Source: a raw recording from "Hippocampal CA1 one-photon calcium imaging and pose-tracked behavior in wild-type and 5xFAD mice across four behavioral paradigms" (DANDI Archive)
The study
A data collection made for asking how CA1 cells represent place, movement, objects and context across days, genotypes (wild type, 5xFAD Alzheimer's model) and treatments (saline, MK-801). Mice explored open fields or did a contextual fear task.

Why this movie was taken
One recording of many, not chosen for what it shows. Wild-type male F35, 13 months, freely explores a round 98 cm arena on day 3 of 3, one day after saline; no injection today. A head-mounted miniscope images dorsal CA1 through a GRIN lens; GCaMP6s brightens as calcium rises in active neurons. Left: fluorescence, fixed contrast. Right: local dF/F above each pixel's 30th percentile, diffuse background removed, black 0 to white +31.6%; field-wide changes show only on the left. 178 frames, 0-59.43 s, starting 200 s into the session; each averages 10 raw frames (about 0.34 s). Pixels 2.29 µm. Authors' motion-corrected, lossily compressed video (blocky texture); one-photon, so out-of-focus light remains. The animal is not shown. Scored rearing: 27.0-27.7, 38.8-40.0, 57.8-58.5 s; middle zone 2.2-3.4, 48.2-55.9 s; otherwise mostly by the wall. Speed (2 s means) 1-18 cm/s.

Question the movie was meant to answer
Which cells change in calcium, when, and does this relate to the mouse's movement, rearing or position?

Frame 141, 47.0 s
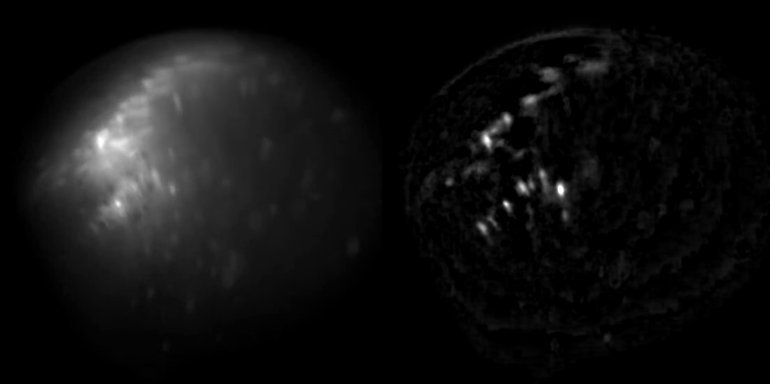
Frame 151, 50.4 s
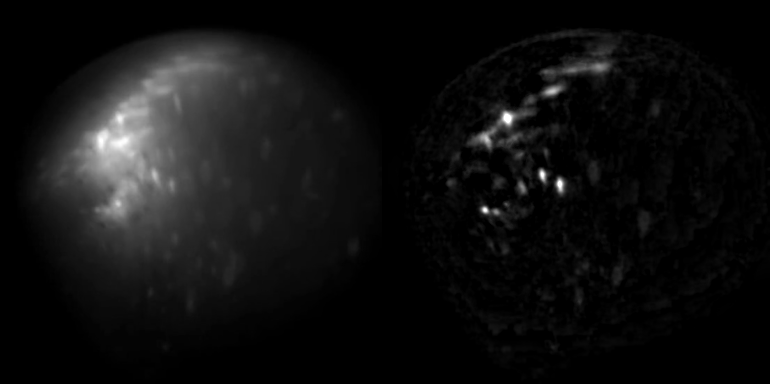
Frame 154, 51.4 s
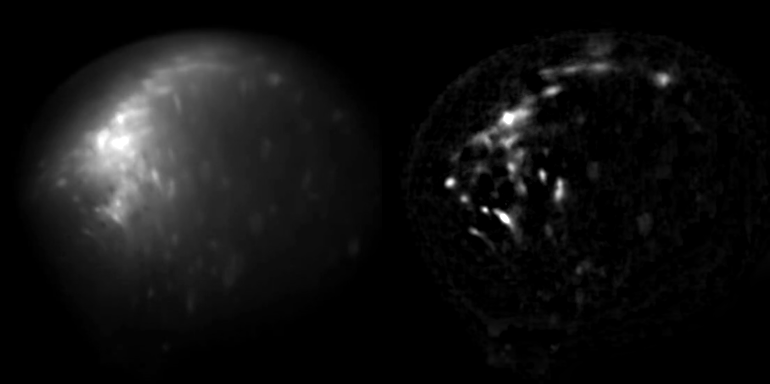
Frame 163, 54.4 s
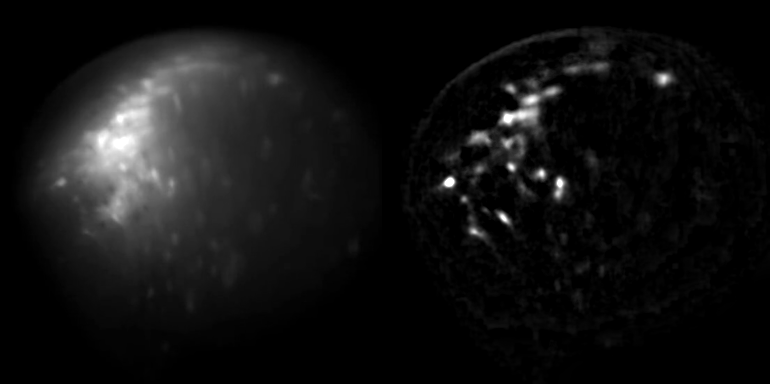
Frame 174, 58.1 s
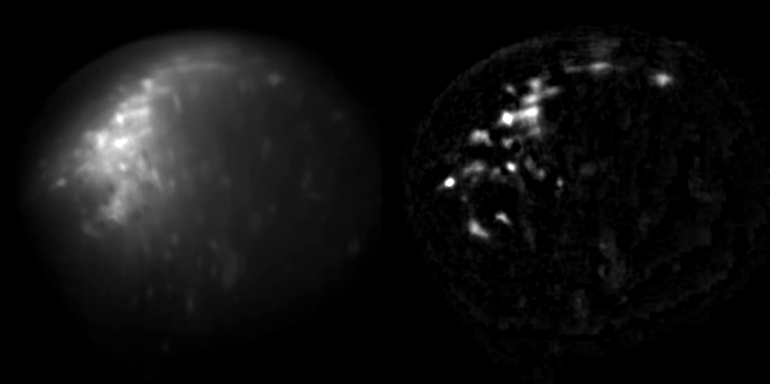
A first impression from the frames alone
Mass recruitment during the second middle-zone visit, with little change in the diffuse signal. Between 50.4 and 51.4 s the area of strongly raised fluorescence about doubles while raw field fluorescence gains only about 5%. New cells in separate places include an elongated lower cell, the outer round cell and the far cell. This looks like a change of active set rather than a gain change. Inference: a shared switch to an interior-of-arena map, a route or goal state, or a population event. The brief first visit (2.2-3.4 s) had no such effect. Cells remained active after exit, so zone tuning is not shown.

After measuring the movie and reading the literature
Several hippocampal spots brighten during one arena crossing
While a mouse crossed the inner part of a round arena, at least six spots in its hippocampus brightened within about two seconds, but once neighbouring spots that may share light are counted once, the coincidence is no larger than chance, and it did not repeat reliably on other visits to the inner part.

As mouse F35 crossed the inner part of the arena, several CA1 spots brightened. The bright area went from 743 to 1554 pixels between 50.4 and 51.4 s while the whole field gained 4.7% and pixels away from active spots 1.8%. All six spots measured outside the flank rise 40-100% in the untreated left panel, without a matching image shift.

Whether this is a mass event is another matter, and the decisive test went against it. Counting every detected spot, 12 of 72 rise together, more than chance (jitter p=0.004). Keeping only spots at least 46 um apart, 5 of 41 do, which is within chance (p=0.15 and 0.39), although eight planted synchronous spots would be seen. Thinning costs power, so modest synchrony is not excluded. Detection settings matter too: the event is both largest and significant in five of nine, and in left-panel detection an episode near 39 s at the wall recruits more spots, 26 against 21 of 230. Nor is it a notable change of active set: the population correlation across it is at the 23rd percentile, while the largest turnover, at 40.0 s, is by the wall.

The suggested interior-map switch is not supported. The burst starts about 2.2 s after entry. At that delay this entry stands at the 96th percentile, but of nine other entries in four movies only one, in F14, exceeds the 90th; this mouse's first visit and its day-2 visit are at the 37th and 2nd. The day-2 visit did not reassemble the pattern (r=0.07, within the null). Four of the six spots had weaker transients earlier outside the middle zone, though two had almost none. 

What is seen: staggered brightening of separate spots and slow decay beyond zone exit. What is untested: place, heading, route, ripples and cell identity, since no path, LFP or cell masks are supplied. The likeliest explanation (inferred, about 55%) is unremarkable sequential CA1 activity on one path, stacked by a slow indicator and enlarged by shared light between neighbours. A network burst remains possible; F38, by the wall, has one that survives spacing (10 of 66).

Interior-sensitive dorsal CA1 cells are already described (PMC9744181), scattered cells sharing fields are expected (PMC12933062), and CA1 synchrony in exploration is reported on a finer time scale (PMC12517686). The dataset record mentions no such event. Nothing new is established. The full session with tracked position and extracted cells would settle it.

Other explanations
(1) Shared switch to an interior, route or goal map: about 0.05. For: this entry is at the 96th percentile at 1.5-3.5 s delay, and F14's 50.7 s entry at the 93rd. Against: the other 8 of 9 entries at 2nd-88th, including this mouse's first visit (37th) and its day-2 visit (2nd); turnover not unusual; day-2 rise-map correlation 0.07, inside the null (95% = 0.074), with the fields registering at r=0.83; cells stay bright after exit.
(2) Network burst (ripple- or theta-related): about 0.15. For: all-spot synchrony; a well-spaced burst in F38, 10 of 66, p=0.001-0.007. Against: 5 of 41 here; onsets spread over about 1 s; mean speed 7-8 cm/s. Cannot be timed at 0.34 s without LFP.
(3) Locomotion or arousal gain: about 0.1. For: raw field follows speed (r 0.64 at about 1 s lag) and keeps rising to frame 166. Against: off-cell +1.8% at onset. Speed is known only as 2 s means.
(4) Mostly optical or display effect: about 0.15 for the apparent scale (shared light, clipping, background subtraction), about 0.03 for the rise itself, which is in the left-panel raw values.

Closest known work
Nearest: PMC9744181 (opened, passages): one-photon dorsal CA1 imaging in mice in an open field; 68% of WT cells centre-sensitive by amplitude, 31% by event rate; 88%/59% mobility-sensitive; 65% of WT centre cells active in the 1 s before entry. Same: method, region, cells raised in the interior. Differs: per-cell averages in a 72 cm square; here one visit, about 2 s after entry, unrepeated. Left as new: nothing established.
PMC12517686 (opened, passages): voltage imaging, synchronous CA1 ensembles in about 25 ms windows in locomotion and immobility. Differs: time scale far below 0.34 s; novel maze.
PMC12933062 (opened, passages): two-photon CA1 in foraging mice; place fields not topographical, so scattered cells can share a field; it also names bleed-through between neighbours as a possible source of false local correlation.
PMC8775446 (opened, passages): CA1 place cells on a circular track in free exploration; no comparable event in the passages read.
PMC12405281 (opened, passages): miniscope and LFP in 5xFAD in fear conditioning, network-spike measures; different task.

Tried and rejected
Motion/focus: registration and sharpness show no jump; its control recovered a 1 x 2 px roll as 0.6 to 0.8 x 1.75, so shifts are slightly underestimated. Uniform gain: off-cell +1.8%. Display scaling: rises present in raw left panel. 
Processing: averaging 10 raw frames (0.34 s) hides fine timing but cannot merge onsets spread over frames 151-154. The 30th-percentile baseline and background subtraction exaggerate area and contrast. Lossy compression and one-photon blur can make neighbours co-vary, which is what the spacing test removes. The 59 s excerpt of a session of about 12 min offers only two visits and was not chosen for this event, but the event was chosen by a reader after viewing, so p-values are optimistic.
Zone-entry locking and day-2 reassembly: not found. Day-2 traces of the event spots stay at 0.18 or less while other pixels reach 0.63, so the measure sees activity. Failed scripts: checks.

